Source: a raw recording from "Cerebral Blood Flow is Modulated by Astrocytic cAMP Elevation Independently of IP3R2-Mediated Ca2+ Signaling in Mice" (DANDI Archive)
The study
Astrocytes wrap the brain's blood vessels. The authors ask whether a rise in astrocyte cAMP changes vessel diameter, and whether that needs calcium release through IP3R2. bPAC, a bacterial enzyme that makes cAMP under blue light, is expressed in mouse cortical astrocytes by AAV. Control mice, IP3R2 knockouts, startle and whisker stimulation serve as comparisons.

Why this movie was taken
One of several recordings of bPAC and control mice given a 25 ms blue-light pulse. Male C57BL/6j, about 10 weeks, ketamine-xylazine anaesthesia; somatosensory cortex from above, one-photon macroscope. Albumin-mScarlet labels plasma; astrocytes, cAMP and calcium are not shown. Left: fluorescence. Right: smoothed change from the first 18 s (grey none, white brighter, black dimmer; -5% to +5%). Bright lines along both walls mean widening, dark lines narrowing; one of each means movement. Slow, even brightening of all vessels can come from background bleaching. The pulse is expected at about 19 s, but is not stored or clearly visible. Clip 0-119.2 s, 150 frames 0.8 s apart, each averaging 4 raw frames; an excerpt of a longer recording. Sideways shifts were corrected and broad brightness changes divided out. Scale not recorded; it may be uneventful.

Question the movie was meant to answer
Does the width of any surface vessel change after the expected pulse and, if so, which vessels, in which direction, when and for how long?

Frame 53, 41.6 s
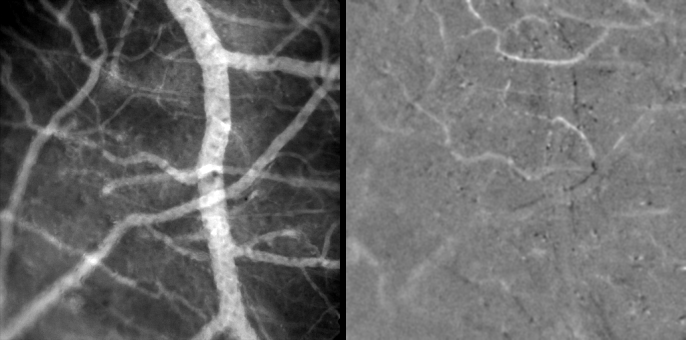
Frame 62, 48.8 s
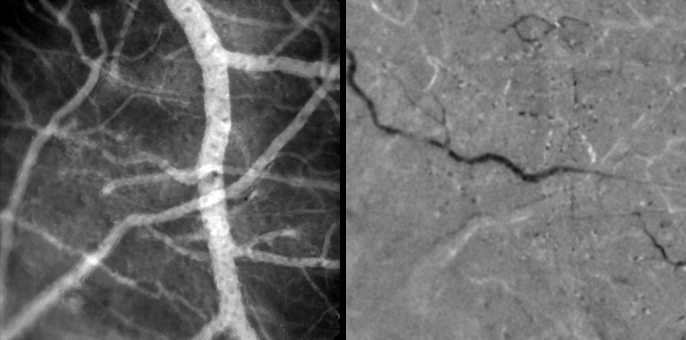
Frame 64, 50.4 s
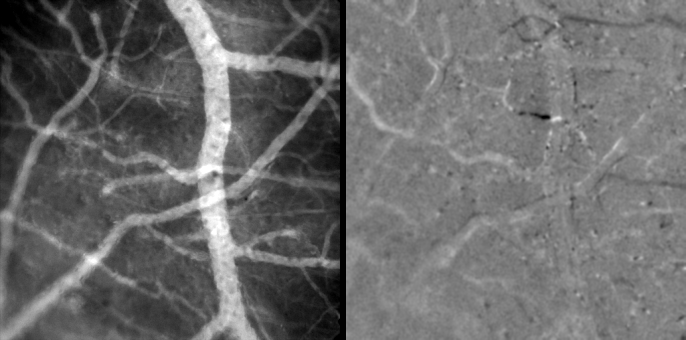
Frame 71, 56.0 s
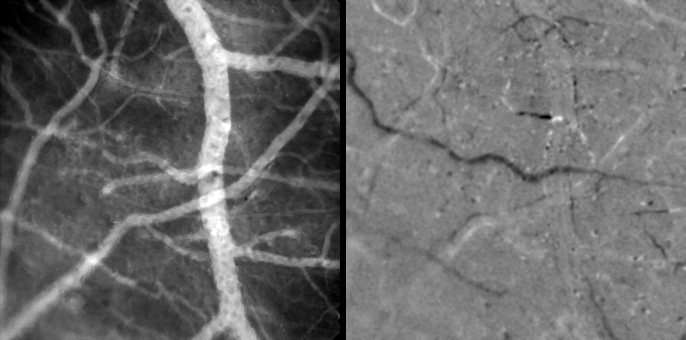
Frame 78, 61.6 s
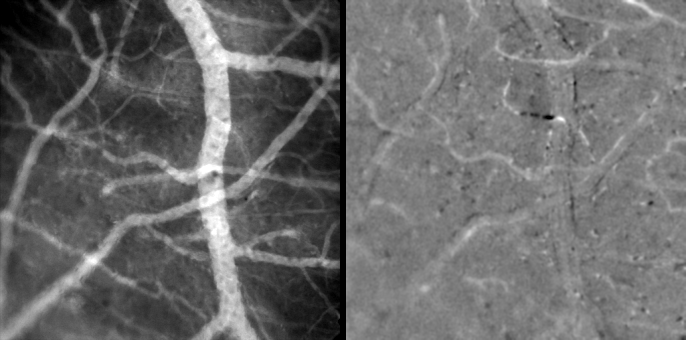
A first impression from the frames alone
The stall leaves red-cell-rich blood behind and plasma ahead of one fixed point. Seen: from 50.4 to 61.6 s a very dark stretch ends sharply at the trunk's left edge and a very bright one starts immediately beyond it; the pair hardly moves and is gone when dark blood runs through by 64.0 s. Inference: a simple halted column would freeze whatever mixture was there, but packed red cells on one side and plasma on the other is what a leaky plug, such as a lodged white cell that passes plasma and holds red cells, would make. The fixed point coincides with the trunk edge, so compression or a change of depth where it crosses the vein may also hold cells there. The abrupt appearance at 49.6 s fits a pre-existing cell-plasma boundary carried in by the jerk, which is the main rival.

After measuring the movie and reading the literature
Stalled vessel freezes ordinary red-cell and plasma stretches
When blood in one small brain vessel stopped for about 12 seconds, a red-cell-rich stretch and a plasma-rich stretch sat side by side, but the red-cell side did not build up as a leaky plug should make it do, so most likely they were simply carried in together and stopped there.

The tributary is a thin vessel crossing the large trunk. Only plasma is labelled: dark means more red cells, bright more plasma. A kymograph shows stop-and-go flow, with the pattern changing in most frames but sometimes locking. Eight such windows were examined, six found by criterion and two by eye. The first covers nearly all of the 18 s reference period, so I re-referenced everything to flowing frames.

The finding is real. From 49.6 to 61.6 s a red-cell-rich stretch (-3.2%) meets a plasma-rich stretch (+2.3%) at the trunk's left edge, absent from neighbouring tissue lines and present in the left panel. At frame 79 dark blood replaces it.

The mechanism proposed, a plug passing plasma and holding red cells, could not be tested directly: no cells are labelled. Its visible consequences could. The pair is at nearly full strength in the first full held frame. From then on, cells held back should have darkened the last 15 px by about 0.39%; instead this stretch became 0.39 +/- 0.13% lighter, and the whole dark column did not darken (+0.08 +/- 0.14%). The boundary creeps about 3 px with registration steady to 0.02 px. The strong dark-to-bright pair occurs in 1 of 8 holds; in the other seven that step is at most 1.2%.

Several measurements speak against a plain frozen column. The dark column shortens by 4.2 +/- 3.3 px and loses dark signal. Creep is about 7 px upstream, 4 at the boundary and 2.6 downstream, while the apparent width rises only from 3.5 to 4 px. The plasma stretch grows slightly, not significantly. The strongest step falls at s = 71-74 px in four of eight windows, two with opposite polarity. A side branch, change of depth or optical change at the trunk could account for these; none was tested. So the trunk edge may help set where an edge is seen, without a plug.

The best explanation is the rival the first reader named: a boundary between cell-rich and plasma-rich blood, carried in by the jerk and halted near the trunk edge. This is inferred, since arrival takes less than the 0.8 s frame. What stopped the flow is unknown. Averaging cannot create a 12 s pattern but hides its formation.

Frozen mixed columns appear in two of five other movies, in an incomplete search. One stall precedes the expected light pulse. Stationary red-cell shadows in stalled cortical vessels are already described (PMC10495839; PMC11537984). The source paper was unavailable; its record does not mention stalls.

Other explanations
(a) Leaky plug, such as a lodged white cell: about 5%. For: sharp edge, shortening column, graded creep, slight non-significant growth of plasma. Against: blood behind the boundary lightens instead of darkening, boundary creeps about 3 px, creep is graded also beyond it, pair in 1 of 8 holds. (b) Fixed feature at the trunk edge (compression, change of depth, or optical contrast changing over the bright trunk): about 12% as a contributor to where the edge sits. For: strongest step at s = 71-74 in 4 of 8 hold windows, and a faint static line there. Against: opposite polarity in two of those four; the other dark-to-bright case is only +1.0% against +5.3%. (c) Baseline or display artefact as the whole cause: under 3%; pair survives rebasing and is in the left panel. (d) Side branch near s = 40 supplying or draining blood: possible contributor to graded creep and lost dark signal, untested. (e) Light pulse as the cause of stalling: not supported; one stall runs from the clip start to about frame 20, ahead of the expected pulse. (f) Dark slugs in the large tortuous vessel: 2 of 13 jumps near slugs, 2.7 expected, p = 0.85.

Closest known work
Nearest: PMC10495839 (opened by passages; Giblin 2023). Same: cortical vessels stall briefly, red-cell shadows stay in place for two or more frames, and the intensity pattern along the vessel stays correlated until flow resumes. Different: two-photon capillaries, not a one-photon surface tributary; a cell-rich/plasma-rich pair is not discussed in the passages read. What is left as new: only that one such frozen pattern happened to have a strong edge by a larger vessel, which I do not regard as a new finding. PMC11537984 (opened by passages; Korte 2024): stalled blood appears as shadows in dye-filled plasma, blocks with and without neutrophils or monocytes; cells labelled, AD or injury setting. PMC8754422 (opened by passages; review): stalls attributed mainly to leukocytes. PMC12340613 (opened by passages): brief stalls cause hypoxia; occlusions may disturb haematocrit through phase separation. PMC6501506 and PMC6508667 were not available. No paper on plasma filtering past a plug was found in searches of titles and abstracts.

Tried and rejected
Baseline imprint: rebased to flowing frames; pair remains. Image motion: shift 0.02 px or less during the hold. Clipping: about 1% of hold samples near black, none near white; the darkest core is close to the -5% limit, so core darkening could be partly hidden, though the 15 px mean lightened. Averaging and projection: averaging 4 raw frames cannot create a pattern held for 12 s, but it hides how the pair arrived; one-photon imaging integrates depth, so contrast can change where the vessel overlies or underlies the trunk, and foreshortening could grade the creep; resizing to 340 px limits width to about half a pixel at best. The excerpt (raw frames 231-830 of 1600) limits the number of holds counted. A fixed-window dark area was dropped because both models could change it, and replaced by the moving-edge test of a check. Tracing the boundary upstream before the stall was ambiguous (best r 0.50 at -39 px). Slug trigger rejected by circular shift. The packing prediction is a simple mass-balance estimate of mine, not a fitted flow model.

